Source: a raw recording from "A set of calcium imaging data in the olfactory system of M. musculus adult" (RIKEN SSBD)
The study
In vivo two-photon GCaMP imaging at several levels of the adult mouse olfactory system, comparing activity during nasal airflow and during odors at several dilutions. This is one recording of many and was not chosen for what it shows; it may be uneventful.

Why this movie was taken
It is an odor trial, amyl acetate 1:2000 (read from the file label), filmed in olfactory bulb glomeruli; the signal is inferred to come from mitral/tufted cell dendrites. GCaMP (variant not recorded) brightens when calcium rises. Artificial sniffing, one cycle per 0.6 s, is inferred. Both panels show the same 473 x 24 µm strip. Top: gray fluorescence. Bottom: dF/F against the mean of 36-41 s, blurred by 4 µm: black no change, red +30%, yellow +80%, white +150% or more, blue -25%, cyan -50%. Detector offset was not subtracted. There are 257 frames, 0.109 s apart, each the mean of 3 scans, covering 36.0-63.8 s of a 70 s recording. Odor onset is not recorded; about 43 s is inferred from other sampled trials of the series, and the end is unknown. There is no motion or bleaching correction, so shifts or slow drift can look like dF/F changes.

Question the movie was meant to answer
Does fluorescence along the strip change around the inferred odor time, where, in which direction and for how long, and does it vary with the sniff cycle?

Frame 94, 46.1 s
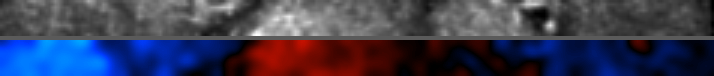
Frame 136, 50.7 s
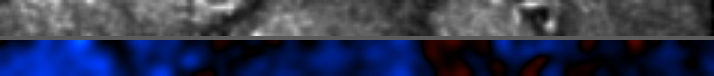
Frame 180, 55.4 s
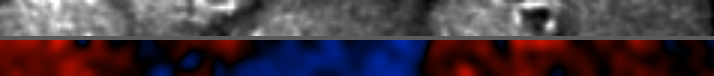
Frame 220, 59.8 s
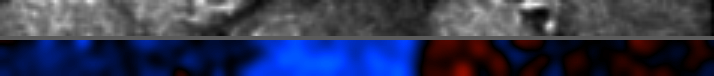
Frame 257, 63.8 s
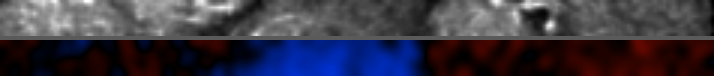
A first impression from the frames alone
Odor excites one half of mid-strip, but the later low affects both halves. At 44.7, 47.8, 50.2 and 55.0 s the rise is concentrated in the half beside the gap, while the other half is weak or below its mean. From 56.6 to 59.8 s both halves are deeply low, up to the same sharp far border, with a shallower seam between two deeper zones at roughly the place where odor excitation had faded. The seam supports two adjoining units. The low does not scale with local excitation, so adaptation or afterhyperpolarization of the excited tufts is a poor sole explanation. Guess: shared inhibition recruited at odor offset covers both units.

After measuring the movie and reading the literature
Odor rise is graded; the later low even
In one recorded odor trial, a patch about 100 micrometres wide in a mouse's smell centre brightened more at one end than the other, then dimmed almost equally everywhere when the odor stopped; the cause is unknown, and nothing in the recording requires two separate units.

First, what could not be tested: there is no second odor trial, no border label, no depth series and no calcium-insensitive reference. The pattern is one territory in one trial, and its cause is open.

The territory is about 100 um wide, a usual glomerular size. Before odor it pulses as one body, with amplitude 0.10-0.12 and sniff phase shifting only 10 ms end to end. During odor the end beside the gap is higher than the far end in 19 of 19 sniff cycles and in all 10 row bands; in the low after odor that difference is within noise in 6 of 6 cycles. Early sizes run from +0.127 to +0.023, while the low is -0.21 to -0.23 everywhere. Scaled to sniff amplitude, both display channels agree; unscaled gray is deeper at the far end. Drift, focus and bleaching do not explain the pattern.

The first reader's details need changing. Every part rises first. The seam is a fixed, weakly modulated spot, seen in both movies, and excitation does not fade there. A sharp border fits worse than a slope (R2 0.73-0.75 against 0.87), yet a border blurred over 20-30 um fits nearly as well. Two overlapping units are therefore not needed, but not excluded.

The low does not grow with visible excitation. The pixel correlation is 0.03 in one channel and positive in others, meaning that more excited pixels dim less. That argues against a purely local after-effect, as the first reader said. It does not establish inhibition recruited at offset. All parts sink during the odor, and the sniff rhythm is about halved afterwards. I infer a territory-wide loss of airflow drive, unmasked at offset; adapted sensory input and bulbar inhibition both remain possible.

The airflow movie does not repeat the pattern. Its onset difference is reversed, and its small offset dip is uneven in 6 of 6 cycles. In both movies near-minus-far runs opposite to the left territory (r -0.88, -0.84), which could mean slow blur or graded inhibition; the relation fails after odor offset, and another neighbour does not predict it.

The nearest paper opened, PMC6265328, reports microdomains in single glomeruli of sensory axons. What is left as new is small: a graded rise with an even low in mitral/tufted signal, once. The likely source paper could not be read. Repeats at other dilutions and depths would decide.

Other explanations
(a) Slow out-of-focus signal mixing into the dimmer far end (F0 0.216 vs 0.430): about 22%. For: near-far runs opposite to the left territory in both movies (r -0.88, -0.84; slopes -0.27, -0.30), and far = 0.91 near + 0.23 left fitted on odor predicts airflow (R2 0.86, against 0.66 for far = near). Against: at sniff frequency the left signal has coefficients -0.12 at baseline and -0.11 to -0.17 through airflow, not +0.23; in odor windows this is unstable (-0.22 to +0.41). Post-stimulus correlation fails in the odor trial (+0.18); another neighbour (140-180) predicts airflow badly (R2 -0.37). A non-sniffing contaminant remains possible. 
(b) Two overlapping glomeruli or a mixed-receptor one: about 16%. For: a broad step fits nearly as well as a plane. Against: continuous phase, PC2 2%, the seam is a fixed spot. 
(c) Shared inhibition recruited at offset, as cause of the low (a separate question): about 25%. For: a drop within 1-2 sniffs of 55.5 s. Against: decline precedes offset; a common adapted input would also be territory-wide. 
(d) Local after-effect scaling with visible excitation: under 10%; the rise-low relation is absent or of the wrong sign. It regains weight if far-end excitation is real but masked. 
(e) Drift, focus, bleaching or scaling as main cause: about 5%.

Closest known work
Nearest opened: PMC6265328, functionally distinct microdomains within single mouse glomeruli, about 4.8% of glomeruli in OMP+/- mice and 24.7% in OMP-/-. Same: uneven odor response inside one anatomical unit. Differs: sensory axons, discrete domains, many odors. Left as new: a graded rise followed by an even low in one mitral/tufted territory, in one trial. PMC8059884 (opened): mitral/tufted suppression usually accompanies reduced glutamate input; no within-glomerulus map in the passages read. PMC4585128 (opened): habituation after prolonged odor attributed to sensory neurons; wide-field, repeat responses. PMC13116878 (opened): airflow contributes to ongoing glomerular activity. PMC6175855, PMC8270923, PMC11908152, PMC6367436, PMC3578271: openings only, not opened.

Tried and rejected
Drift measured with a known-shift control and simulated; the a check estimates are superseded. Focus loss or bleaching: steady 445-510 territory. Averaging: 3-scan means and the sniff-cycle averages cannot create a spatial slope, and all 10 row bands show it, so averaging an oblique edge over rows is not the cause; the 4 um blur (6 px) is too narrow for it, but blur in depth could smooth a border. Excerpting: baseline is from inside this clip, so slow change before 36 s is unseen. Seam as border: rejected. Direct leak of the left signal: disfavoured at sniff frequency. Mid-odor line vs step (0.75 vs 0.71) is not decisive. Not run, because impossible here: repeats, receptor label, depth series, calcium-insensitive reference.

